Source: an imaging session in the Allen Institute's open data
# Seen in time, answered too late: visual cortex in a mouse that brakes before it licks

By its score, this mouse was mediocre at noticing when a picture changed. While it was working, it earned the reward on 55% of changes. Its legs give a different account. It spent most of the task running, and it braked hard at 88% of the changes that arrived during a run. Most of its "misses" were correct answers that came a fraction of a second late, and its visual cortex signalled those changes as strongly as the rewarded ones.

The brake also revealed a telling error. When a flash was skipped, the unchanged picture that followed drove the local network harder than usual and the mouse braked for it, but mainly when a change was due. During the skipped flash itself, a few excitatory cells grew steadily more active, and which cells did so depended partly on whether the mouse was running.

## The circuit and the task

Primary visual cortex (V1) receives the eye's signals through the thalamus and passes them to higher areas, among them the neighbouring lateromedial area (LM). Excitatory neurons carry this traffic. Here they made the calcium indicator GCaMP6f, which brightens when a cell fires. A two-photon microscope imaged each area about 11 times a second at four depths from 77 to 377 µm, roughly from upper layer 2/3 to layer 5.

The 444 outlined cells came down to 375 once probable duplicates were merged: 227 in V1 and 148 in LM. The neuropil, the mesh of axons and dendrites between cell bodies, gave a second signal that pools the local excitatory network. Its glow was subtracted from each cell.

The mouse, a 171-day-old male, was head-fixed but free to run on a disc. It watched one of eight natural pictures flash for 0.25 s every 0.75 s, with grey in between. A lick within about 0.75 s of a change of picture earned water, and a premature lick postponed the change. About 4% of flashes were skipped, never directly before a change. The mouse had been trained on other pictures and had seen these in three earlier sessions. It worked for 47 minutes of the hour and then gave up. Grey screens came before and after the task, and a short film ended the session.

The basic picture code was ordinary. Of the 375 cells, 157 (42%) responded to the onset of at least one picture, and 94 of these "picture cells" to only one. The count is a strict one, since gentler subtraction of the neuropil gives over half. The population identified the picture on 96% of held-out repeat flashes during running. All measurements below come from this one session in one mouse.

## Most misses were late answers

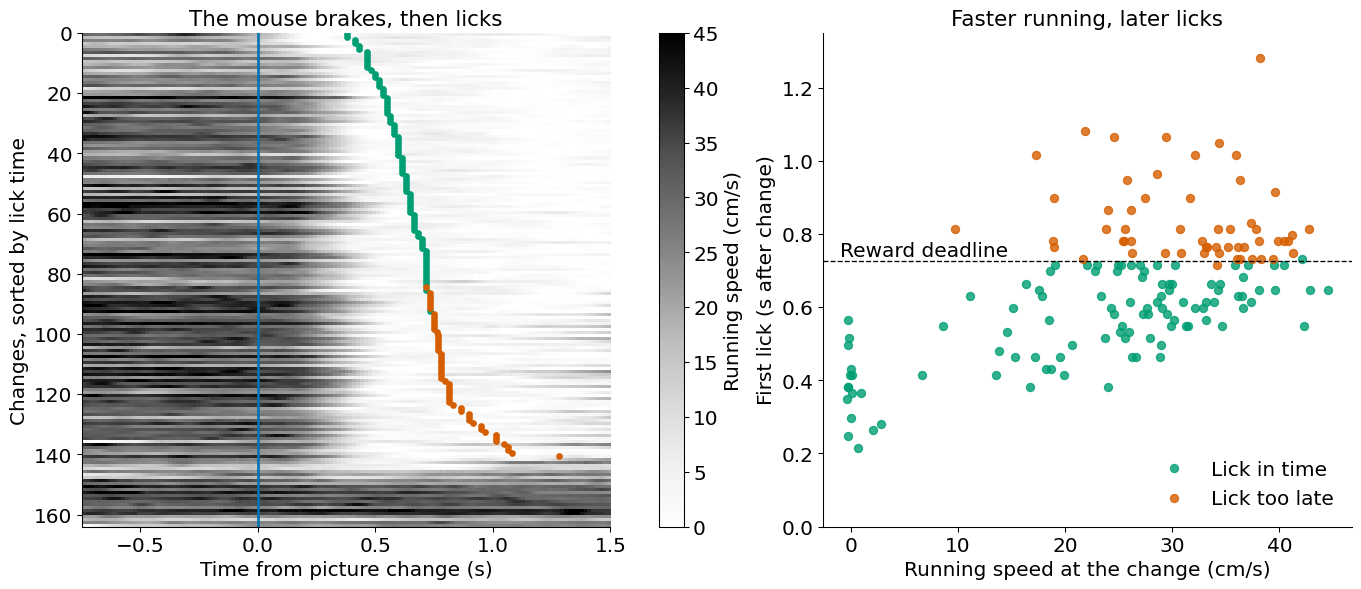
The left panel shows the 164 changes that arrived while the mouse was running faster than 10 cm/s. On 145 of them it lost more than half its speed before the next flash. It did so on only 12% of unchanged flashes at comparable times. Speed was clearly falling 0.17 s after the change and had halved by 0.32 s. The tongue came much later. The first lick took a median of 0.37 s from a standstill but 0.70 s from a run, almost exactly at the deadline.

Of the 86 changes scored as misses during the working period, 55 drew a first lick between 0.7 and 1.1 s. Only 4% of comparable unchanged flashes drew one in that interval. The reward rate fell from 75% when the mouse was nearly still to 36% above 35 cm/s. Yet the chance of a lick within 1.5 s did not fall: it was 79% and 88%.

Mice in this task typically stop running to lick (Garrett and colleagues, 2020, eLife), and the likely cause of the delay is that stopping from a fast run takes time. Running cost this animal rewards without any sign of dulling its sight. Its hits and misses therefore differ mostly in the timing of a movement.

## The cortex signals a change before the brake, whatever the outcome

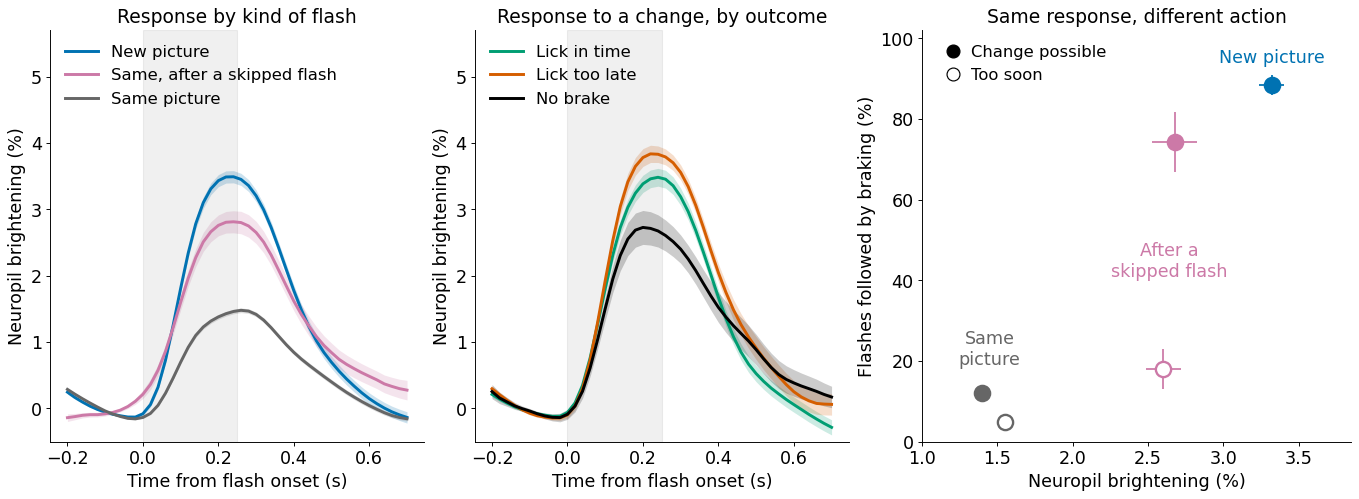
During running, a repeated picture brightened the neuropil by 1.4% and a changed picture by 3.3% (left panel). The two responses separated 70 to 90 ms after onset, in V1 and LM alike, which is nearly a tenth of a second before clear braking. The ratio lay between 2.1 and 2.8 in all eight planes. Braking did not create the difference, because it also appeared when the working mouse stood still (2.8% against 1.5%).

Cell bodies agreed, though less uniformly. Among 140 picture cells whose favourite picture was established on separate trials, the mean rise was 1.8 times larger when that picture had just replaced another. The change won in all 8 cells at the top of V1 and in 30 of 32 at 279 µm in LM. At the two middle depths of V1 it won in only 37 of 71. Repeats also look smaller because they ride on the fading calcium of the previous flash. Allowing for this leaves a ratio of about 1.4 in the cells and 2 in the neuropil.

Late answers did not come from weak signals (middle panel). The neuropil rose by 3.3% before timely licks and by 3.7% before late ones, and picture cells responded about equally to both. The 19 changes that the mouse ran straight through did evoke less, 2.6%. However, eight of these were changes to a single, rather weak picture. With picture identity allowed for, the shortfall was a marginal half a percentage point, and none was detectable in the first 0.2 s. The cells still identified the new picture on 18 of the 19.

The cortex also gave little warning of false brakes, those made to an unchanged picture. On a scale where 0.5 is chance and 1 is perfect, the cells predicted them with a score of 0.62 just before the flash and 0.59 in its first 0.2 s. The picture, elapsed time, speed and pupil together did as well (0.66). Only after slowing had begun did the cells' score climb, to 0.83 and then 0.96. Part of that climb is probably mechanical, because braking shifted the brain under the microscope and the shift alone scored about 0.9.

The probable source of the change signal is adaptation. Pathways used by the repeated picture weaken, and a different picture arrives through rested ones. Hu and colleagues (2021, PLoS Computational Biology) found that a model with depressing synapses captures features of both cortical activity and the errors of mice in this task.

## A skipped flash fools the mouse mainly when a change is due

If adaptation is the memory of the last picture, a longer pause should partly erase it. After a skipped flash, the same old picture raised the neuropil by 2.7%. Some of that rise reflects a lower starting point, since the previous response had longer to fade. Measured from the level before the skip, it was 2.2% against 1.6% for an ordinary repeat. Picture cells also started lower but peaked no higher than usual for their favourite picture, so the evidence for recovery rests mainly on the neuropil.

Hu and colleagues reported that mice tend to respond to the picture after a skip, and seldom to the skip itself. This mouse did the same, and its braking shows when the error occurs. Real changes never came within ten flashes of the previous change or within 3 s of a lick. Once both waits had passed, the mouse braked for the returning picture on 26 of 35 occasions (74%), against 17% for the skipped flash itself. When it was too soon for a change, it braked on only 11 of 61 (18%). Ordinary repeats showed the same pattern at a lower level, 12% and 5%.

The neuropil response after a skip was the same in the two cases, 2.7% and 2.6% (right panel above), and so was the median running speed. Equal cortical responses thus went with a fourfold difference in action. A plausible reading is that V1 and LM report how fresh the input is, and a later stage decides whether that report matters now. The gate might be a learned sense of timing. Reluctance to stop again soon after stopping may add to it, although the difference persisted more than 3 s into a run (73% against 33%). A subtler cortical pattern than overall response size could also contribute.

## Some gap cells prefer running, others rest

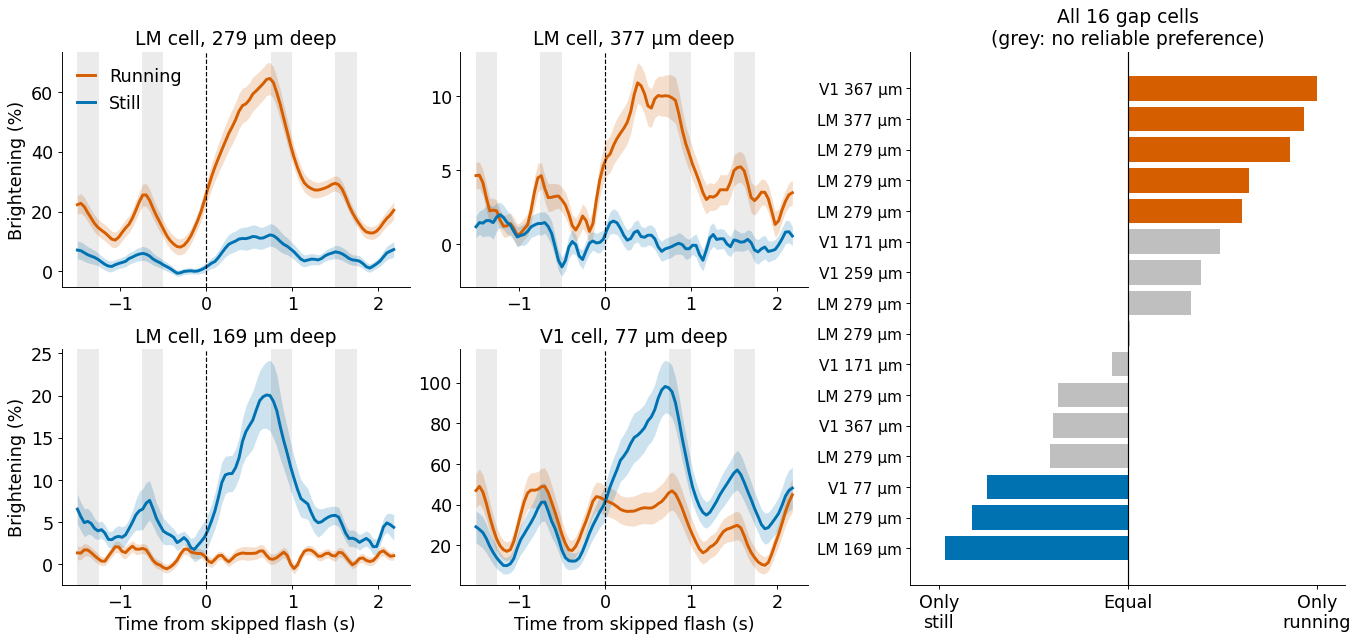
Sixteen cells (4%) brightened when a flash was skipped, whereas randomly shifted skip times almost never yielded even one. Ten lay in LM and six in V1. Eight were in the LM plane at 279 µm, where they made up 13% of cells, against 3% elsewhere, though leakage between planes makes that depth less certain. In the figure, grey bands mark pictures and the dashed line marks the missing one.

These gap cells do not appear to detect a broken expectation. Fourteen of the 16 were already brightening late in ordinary grey intervals, and each picture cut that rise short. When no picture came, the rise continued, typically peaking 0.7 to 0.8 s later as the next picture arrived. Most were not simply fond of grey either. In 12 of them, activity on the long grey screens, when the mouse seldom ran, was less than half that reached during a skip.

The surprise was that half of them depended strongly on what the mouse was doing. Five responded mainly during running and three mainly during stillness. One LM cell brightened by 45% during running and 11% during stillness. Another brightened by 14% during stillness and hardly at all during running. Preferences agreed between alternate skips (rank correlation 0.84 across the 16 cells). They also held within the working period, so the late loss of interest does not explain them. Resting brightness differed by at most about 6% between the two states, which argues against cells moving out of focus.

Running may stand in for something else. In two of the strongest cells, gaze direction explained the response better than speed did. One "running" cell also responded when the mouse stood and licked, which points to arousal.

Electrode recordings in this task show cortical firing that ramps through a skipped flash without interruption (Nitzan and Buzsáki, 2025, Science Advances). Similar ramps are prominent in VIP interneurons once pictures are familiar, but rare in upper-layer excitatory cells (Garrett and colleagues, 2020). VIP cells inhibit other inhibitory cells and so can release excitatory ones. My guess is that gap cells rebound from the inhibition each picture brings, and that behavioural state sets which of them are close enough to threshold to fire. No interneurons were recorded to test this.

## Offset cells weaken when the mouse brakes

In 34 cells, the response came just after a picture disappeared and not at any picture's onset. Unlike most gap cells, they were choosy: 26 responded after only one of the eight pictures.

These cells seemed at first to do the opposite of adapting. Their mean response more than doubled over the ten or so repeats after a change, as if they were counting flashes. But the mouse stopped at most changes and regained its speed over those same repeats. With speed allowed for, about four-fifths of the growth disappeared.

False brakes separate the two explanations, since the picture stays the same while the mouse stops. On those flashes the offset response was about 60% smaller than when the mouse ran on, and about 80% smaller if a change was due. It fell in roughly three cells in four. The eyes jumped on 38% of false brakes, but the response was still nearly halved when they stayed put. Onset responses, which come before most of the slowing, were only about a tenth smaller. The offset cells probably rely on a running-related input that fades within about half a second of braking. A motor habit can in this way make a visual neuron look like a timer.

## Picture responses shrink when the mouse settles down

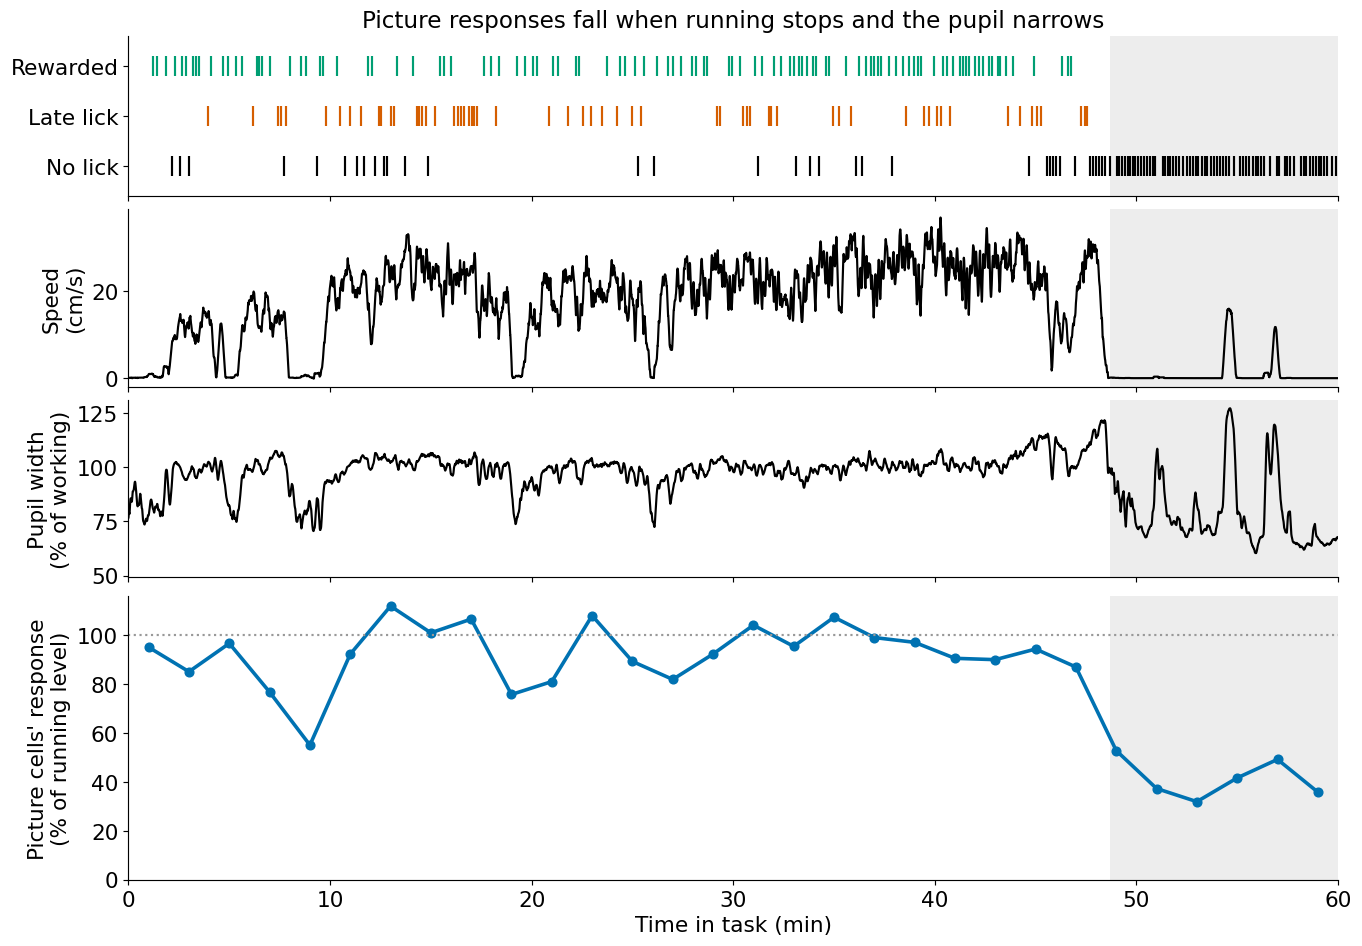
The mouse earned its last reward at minute 47 but ran on for about 100 s. During that stretch, picture cells kept 94% of their usual response. Then the running stopped and the pupil narrowed by 27%. For the last 11 minutes (shaded), picture cells gave only 38% of their running response to repeats. Stillness during the working period had left them at 71%.

The code became poorer as well as weaker. With equal numbers of flashes to learn from, the cells' rise at each flash identified the picture 98% of the time during late running and 59% of the time during the final rest. Much of the information survived, however: their overall brightness in the half second after onset still gave 86%, down from 99%. The change signal survived in proportion. The neuropil rose 1.6% for changes and 0.7% for repeats, nearly the same ratio as before. No boost was detectable after a skipped flash, though only about two dozen such flashes were available.

Fading of the indicator is an unlikely cause. The drop was abrupt, a similar dip accompanied an early rest around minute 9, and the cells' individual calcium transients kept 97% of their size. Brief late runs restored part of the response. Running and arousal are well known to amplify responses in mouse visual cortex, and the withdrawal of that drive is the probable mechanism. Gaze also shifted, but the loss was about as large at matched eye positions. The smaller pupil let less light reach the retina, and its share cannot be separated here.

## Many seemingly unresponsive cells still prefer a picture

In all, 213 cells were excited or suppressed at some point in the flash cycle. Another 51 followed the film but not the flashes. A response in the task said little about the film, which the mouse watched at rest. It drove 36% of picture cells and 31% of the cells that did not follow the flashes.

That left 111 cells (30%) with no response reliably timed to either. Most were plainly alive: 85 produced at least ten clear calcium transients. On average they produced about one every three minutes, at the same rate during the task and the film. Picture cells, by comparison, went from 0.5 transients a minute on the opening grey screen to 1.3 during work.

Yet nearly half of these quiet cells were affected by what was on the screen. Averaged over the whole series of flashes between two changes, their activity depended on which picture was showing, even with neuropil and behaviour allowed for. Chance would give about one such cell. The same held for about half of the cells that followed only the film. They probably receive picture-selective input that only occasionally brings them to threshold. Only about one cell in six showed no visual influence at all. Eight pictures and one film sample very little of the visual world, so many of those probably never met their stimulus.

One V1 cell did something quite different. It stayed at nearly four times its resting brightness for 222 s, then recovered and produced ordinary transients again. No other cell stayed above twice its resting level for more than about 30 s. Whether this was sustained firing or a passing failure to clear calcium is unknown.

## Neighbours have little in common

Each picture cell's preferences were stable, with a median correlation of 0.90 between separate halves of the trials. Those preferences said almost nothing about the cell next door. Tuning correlations averaged 0.04 for cells 25 to 75 µm apart and about zero beyond 200 µm, a marginal difference. They were also near zero between depths. Flash-to-flash fluctuations, with picture, behaviour and neuropil removed, correlated at about 0.003 or less beyond 25 µm within a plane, and no more between V1 and LM. Removing the neuropil can also remove real shared activity, but gentler subtraction still gave only about 0.01 for neighbours and half that for distant cells.

The most striking exception was almost certainly optical. Of 81 outlines at 169 µm in LM, 34 had a correlated partner 110 µm deeper, with correlations reaching about 0.9. The strongest pairs were all displaced sideways by about 16 µm in the same direction. These two planes were imaged at the same instant, and leakage between them would produce just this pattern. Such pairs were counted once throughout. Nine mostly small outlines at 259 µm in V1 also matched cells below them, and may be those cells' ascending dendrites.

What remains fits the familiar view of mouse visual cortex, in which cells with different preferences are finely intermingled. In this animal, what the network shared was broad: a stronger pooled response to a changed picture, and a dependence on whether the body was moving.

